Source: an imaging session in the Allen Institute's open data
# Large gratings quiet the PV interneurons of V1, and conflicting motion recruits them

A high-contrast grating that fills the screen is a standard way to excite visual cortex. In this running mouse it did the opposite to the parvalbumin (PV) interneurons of primary visual cortex, V1. Their calcium signal fell about 40% below its level on a blank grey screen and stayed there for two minutes, while PV cells in three higher visual areas became more active for a time.

A screen full of moving dots excited the same V1 cells, but least when all the dots moved together. The response grew when the dots scattered, or when one small patch moved against the rest. PV activity in this piece of V1 was therefore highest where motion disagreed. In the higher area AM, PV cells tended instead to prefer coherent dots to scattered ones.

## The cells and the experiment

PV cells are mostly fast-spiking basket cells, which inhibit the cell bodies of nearby pyramidal neurons. Other work shows that they pool input from many neighbours and that their summed activity follows the local pyramidal population almost linearly (Dipoppa and colleagues, Neuron, 2018). They are themselves inhibited by somatostatin interneurons. A PV cell's activity thus says something both about how busy its neighbourhood is and about how much inhibition that neighbourhood gets back.

This session comes from the Allen Institute's OpenScope programme. A five-month-old male mouse, carrying the calcium indicator GCaMP6s in its PV cells, watched a screen for 69 minutes with no task. Four areas were imaged together, each at two depths between about 150 and 300 µm, roughly layer 2/3. Counting each cell once where it showed at both depths, there were 123 cells: 23 in V1, 33 in the anteromedial area (AM), 39 in the anterolateral area (AL) and 28 in the rostrolateral area (RL). The mouse ran 96% of the time, at a median 37 cm/s, so nearly everything here describes a cortex in locomotion.

Small flashed gratings first mapped the receptive fields. Two minutes each of full-screen gratings, grey and black followed, and then 2,024 one-second trials of bright dots moving on a dark screen. The dots filled the screen, or only a small central patch, or both with different directions. Their coherence, the share of dots moving the same way, was 0, 60 or 100%. A "response" below is the rise in fluorescence during a trial, as a percentage of the cell's average fluorescence. Trials were only half a second apart, so each rise starts from the tail of the last and understates the total activity. Differences between responses are given in percentage points.

## Large gratings turn V1's PV cells down

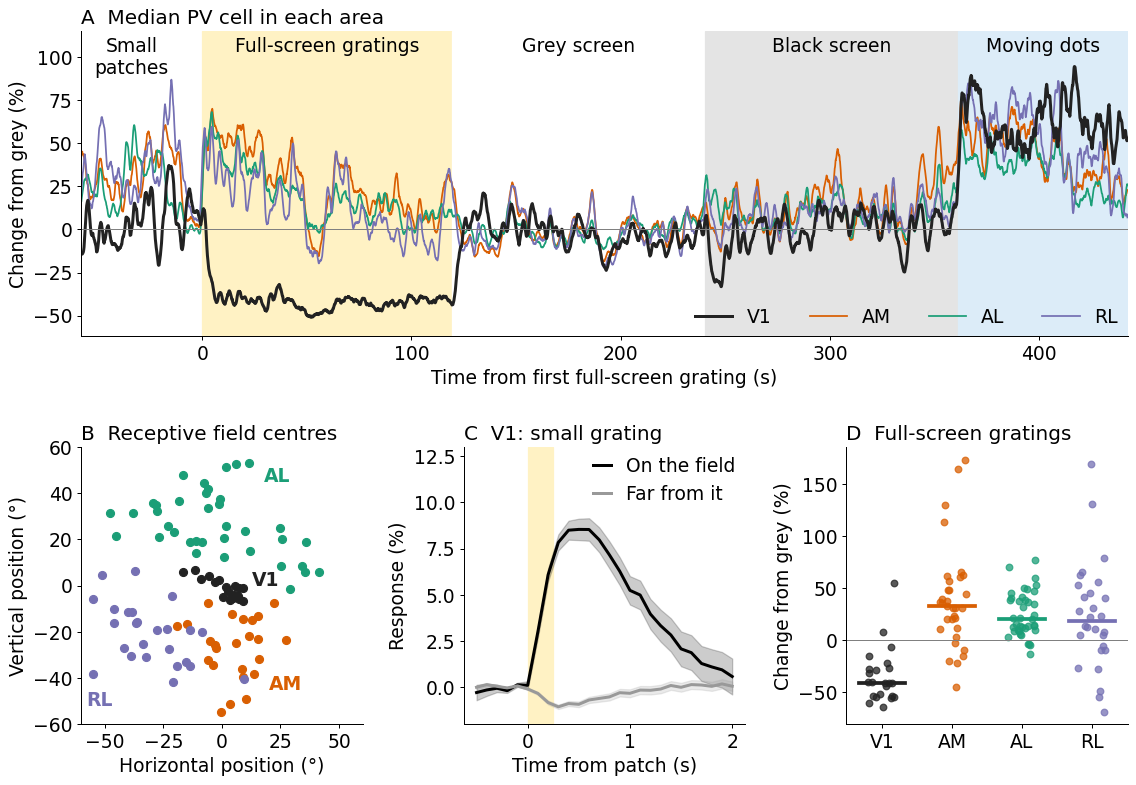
Nearly all the cells, 118 of 123, had a receptive field. Those in V1 were about 24° wide at half height and sat at the centre of the screen, where the dot patch would later appear (panel B). Fields in the higher areas were roughly 40° to 54° wide. AM looked at the lower visual field, AL at the upper field, and RL low and towards the nose.

A small grating on the receptive field excited V1's PV cells by about 8% (panel C). Full-screen gratings of the same contrast, stripe width and speed gave one brief rise and then pushed them down (panel A). Of the 23 cells, 21 sat below their grey-screen level, and the median change was −41%. Of the 20 cells that small gratings clearly excited, 18 were suppressed by large ones. The fall was half complete in about 3 s. It persisted through the half-second gaps between gratings, and was half undone about 2.5 s after the last one. These times include the sluggishness of the calcium signal.

The higher areas moved the other way (panel D). The median cell rose by 33% in AM, 20% in AL and 18% in RL, and only 18 of those 100 cells fell. Even the higher-area cells with fields near the screen centre rose, by a median 20%.

The mouse ran about half as fast during the gratings. At matched running speeds the rises shrank to about 24% in AM, 12% in AL and 10% in RL, but V1 was still down by 38–43%. Pupil size barely differed from that on grey. The same 21 V1 cells were lower than in the grey periods both before and after, which argues against drift. There was, however, only one block of gratings.

The likely mechanism is strong surround suppression. Somatostatin cells respond well to large gratings, especially during running, and they inhibit both pyramidal and PV cells (Dipoppa and colleagues, 2018). PV cells would then lose excitation and gain inhibition at once. Neither partner was recorded here, so this is an inference. Adaptation could also contribute, since the small gratings were quarter-second flashes and the large ones covered the field second after second. What the session does show is that V1's PV cells in this running mouse had a high level of activity on a blank screen, which a strong stimulus could take away.

## V1's PV cells report a patch that moves against its background

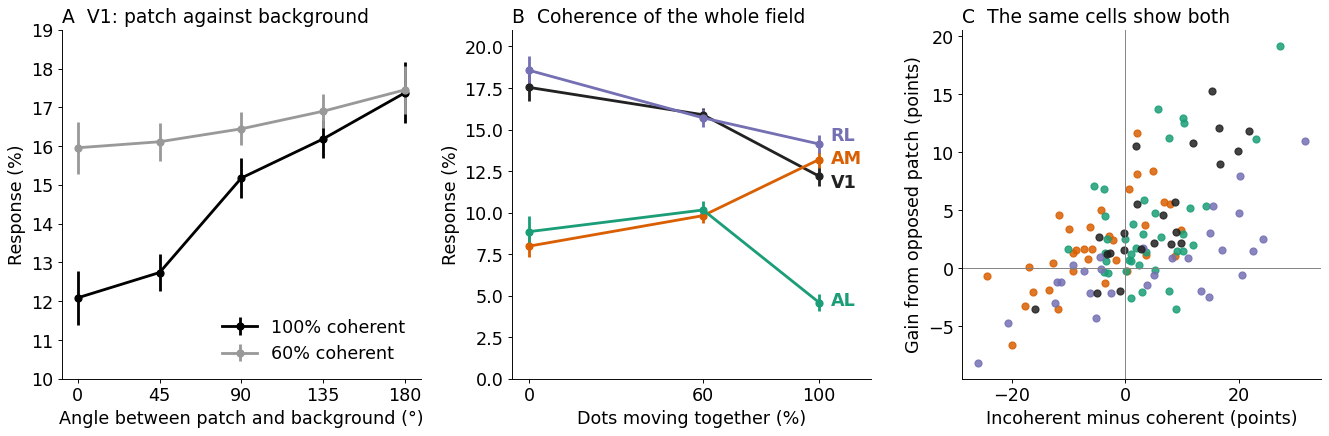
Neither size nor uniform motion was enough to quiet these cells. Wide-field dots excited 121 of the 123 cells, and every V1 cell responded more to them than to the central patch alone. Even fully coherent dots held the median V1 cell about 60% above its grey-screen level. The wide field also put more light on the dark screen, so this is not a pure test of size.

The relation between patch and background mattered (panel A). With fully coherent dots, the V1 response was 12.1% when everything moved together, with no separate patch. It climbed to 12.7%, 15.2%, 16.2% and 17.4% as the patch turned away from the background in 45° steps, so the mere presence of a patch did little. Opposed motion gave a response 44% larger than uniform motion (95% interval, 25–67%). Twenty of the 23 cells leaned this way, and ten were individually significant. The visual response began within about 0.1 s, and the extra response to conflict was detectable by 0.3 s.

The effect remained after allowing for each cell's separate preferences for patch direction and background direction, and for running, pupil size and eye position. It was the same size in both halves of the session and held on trials without rapid eye movements.

It was also local. Across areas, over half of the cells with receptive fields centred within 25° of the screen centre showed it, against about a fifth of those farther out, and the difference held within the higher areas alone. AL and AM carried weaker versions. RL, which looked farthest from the patch, showed none on average.

At 60% coherence the effect almost vanished, because the response without a patch was already high, at 16.0%. Opposed motion reached about 17.4% at either coherence. The simplest description is that uniform motion is partly discounted and that either kind of disorder removes the discount.

Two mechanisms could do this. Surround suppression may be strongest between neurons that prefer the same direction, so that an opposed patch escapes it. Or two directions within one receptive field may recruit two sets of pyramidal cells, both feeding the same PV cell. The recording cannot separate these. In either case an object moving against its background attracts extra PV activity, so any advantage it has in V1 is unlikely to come from PV cells falling silent.

## AM favours coherent dots, while the other areas lean towards scattered ones

Going from fully scattered to fully coherent dots lowered the average response from 17.5% to 12.2% in V1, from 8.9% to 4.6% in AL and from 18.6% to 14.1% in RL. In AM it raised the response from 8.0% to 13.2% (panel B).

Single cells were more varied than these averages. Between 60% and 100% coherence, AL had 30 cells that significantly preferred the noisier stimulus and 5 that preferred the coherent one. The split was 13 to 3 in V1, 15 to 10 in RL, and 8 to 16 in AM. These preferences were stable, with a correlation of 0.96 between the two halves of the session.

Cells that liked scattered dots were also the cells that liked an opposed patch (panel C). Measured on separate trials, the two preferences had a rank correlation of 0.80 in V1, 0.71 in RL, 0.66 in AM and 0.35 in AL. Within each area, then, PV cells spread along a common axis, from those driven by mixed motion to those driven by uniform flow. A plausible cause is that they sample different mixtures of excitatory neighbours. A cell's liking for scattered dots did not predict how much it was suppressed by gratings, so those two effects may have different sources.

Sit and Goard (Nature Communications, 2020), imaging excitatory neurons, found that activity rises with motion coherence in all four of these areas, most strongly in AM, and more in the lower visual field than the upper. The PV cells of AM fit that picture. Those of V1, RL and AL ran the opposite way, although AL ranked second in that study. The AL cells here viewed the upper field, which may explain part of the mismatch. Position is not the whole story, however: AM and RL still differed among cells that viewed the lower field.

## Broadly tuned cells add up to a good direction signal

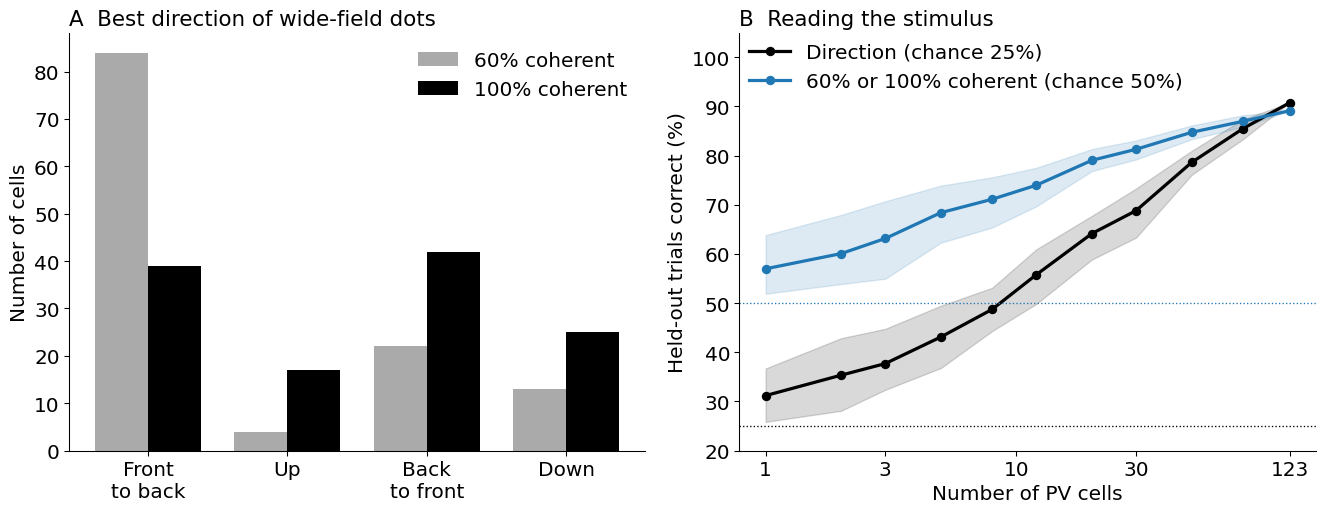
Direction mattered to 114 of the 123 cells, but only modestly. The median cell's response to the direction opposite its favourite was still 64% of its best. Upward motion was the weakest of the four main directions for 66 cells.

The favourite direction depended unexpectedly on coherence (panel A). At 60% coherence, 84 cells responded best to front-to-back motion, the flow that a forward-running animal normally sees. At 100%, only 39 did. In V1 and AL, front-to-back motion was the direction that lost most when it became fully coherent. One guess is that these circuits discount clean flow that resembles the consequence of running. The mouse stood still too seldom to test this.

Small biases added up (panel B). On held-out trials of fully coherent dots, one cell identified which of four directions had been shown 31% of the time, against a chance level of 25%. Eight cells reached 49%, twenty 64%, fifty 79% and all 123 cells 91%. Twenty cells from a single area scored from 54% in AL, whose cells were the dimmest, to 70% in RL. V1 trailed AM when a patch moved differently over its receptive fields, but did at least as well without one. The full population also told 60% from 100% coherence on 89% of trials.

Part of this could be a reflection of behaviour, because running, pupil and eye movements alone revealed the direction on 47% of trials. With their linear contribution removed, the cells still scored 82%.

V1 led for the small patch. It identified the patch's direction within a moving background on 31% of trials, with eight possibilities, while the other 100 cells together managed 18%. That is expected from where their receptive fields lay. The information seems to reside in small differences between cells, as it would if each PV cell inherited a slight bias from its inputs: the four area averages alone identified the wide-field direction only 36% of the time.

## V1 falls when the mouse stops, and the higher areas rise when it slows

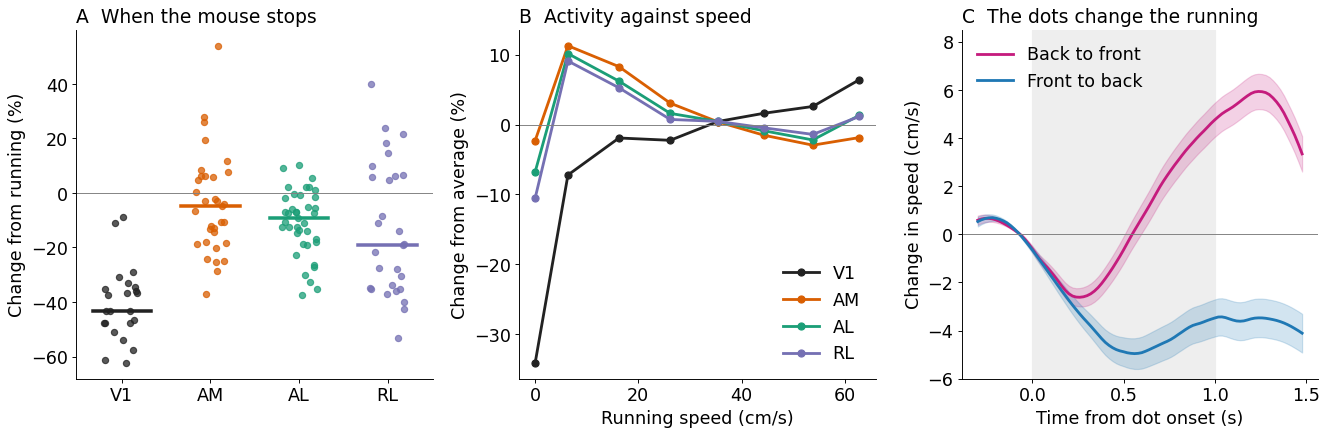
The mouse made three long stops during the dots, lasting 12 to 20 s. All 23 V1 cells fell, by a median 43%, although the stimuli continued (panel A). The median fall was 5% in AM, 9% in AL and 19% in RL. V1 fell in each stop, by 45%, 38% and 33%. The eye was often hard to track in the first two, so eye closure may have contributed, but it was well tracked in the third. The pupil narrowed too, and arousal cannot be separated from locomotion here. In a fourth stop, during the gratings, the areas behaved more alike: the already suppressed V1 cells fell by a further 17% and the higher areas by 12–22%.

Once the mouse was moving, V1 activity rose gently with speed. The higher areas did the reverse, peaking about 10% above their average at the slowest running speeds (panel B). This did not need a moving stimulus. On blank screens, 31 of 33 AM cells were negatively correlated with speed, with a median correlation of −0.23. Slowdowns often came with rapid eye movements, and without those the AM rise was half as large or less. A reasonable guess is that these cells receive signals about changes of pace or orienting, while V1 receives a steadier signal about the running state.

Together the cells predicted 63% of the trial-to-trial variance in speed on held-out data. Twenty AM cells predicted 48%, and twenty V1 cells only 17%.

The dots also acted on the mouse (panel C). Back-to-front motion sped it up by 4.9 cm/s and front-to-back motion slowed it by 3.6 cm/s, with the two courses parting within half a second. This looks like a reflex that stabilises optic flow, and it shows that the untrained animal was using the motion it saw.

## Responses to dots hardly adapt, but sustained activity fades early

Repeating a direction after half a second did not weaken the response. It was 0.7 ± 0.3 points larger than after a perpendicular direction, on an average response of about 11%, and no single cell showed significant adaptation. Between the first and last ten minutes of dots, the median cell kept 92% of its response in V1, 90% in AM and AL, and 76% in RL. That loss probably reflects a drift in focus. A third of the cells grew brighter while the rest dimmed, and relative to its own brightness the median cell in each area lost nothing.

The overall level of activity in the higher areas did fade soon after a new stimulus began. From the first to the last half-minute of gratings, the elevation above grey shrank from 52% to 12% in AM, from 35% to 7% in AL and from 35% to 1% in RL. Over the first two minutes of dots it fell from 68% to 32% in AM, from 48% to 26% in AL and from 71% to 42% in RL, and then levelled off well above grey. The mouse sped up in both periods, which would add to the decline. The rest may be adaptation of the inputs or a waning reaction to novelty. V1 stayed about 40% below grey throughout the gratings, so whatever held it down did not tire.

## Four unusual cells

One deep V1 cell was most active on plain grey. Its signal dropped by 52% under gratings and by 54% on black, the largest fall in darkness of any cell. Since gratings and grey share the same average brightness, it seems to need both light and an absence of pattern.

Another deep V1 cell was especially sensitive to disagreement. It gave 26% to scattered dots and only 4% to coherent ones, and an opposed patch raised its response from 5% to 20%.

An upper RL cell broke the rule of broad tuning. It gave 41% to coherent front-to-back motion and no rise to the reverse. Yet it responded just as well to fully scattered dots, as if a few dots moving the right way were enough.

A deep RL cell produced sparse, very large transients unlike those of any other cell, and gave 71% to downward motion against 9% to front-to-back. Its outline was elongated, so it may be a thick dendrite or a labelled cell of another type.

These are extremes picked from 123 cells in one mouse. Each area was also sampled at a single place in the visual field. The firmest results are those measured within the same cells over hundreds of interleaved trials: PV cells differ stably in whether they favour uniform or conflicting motion, and in this part of V1 most favoured conflict.

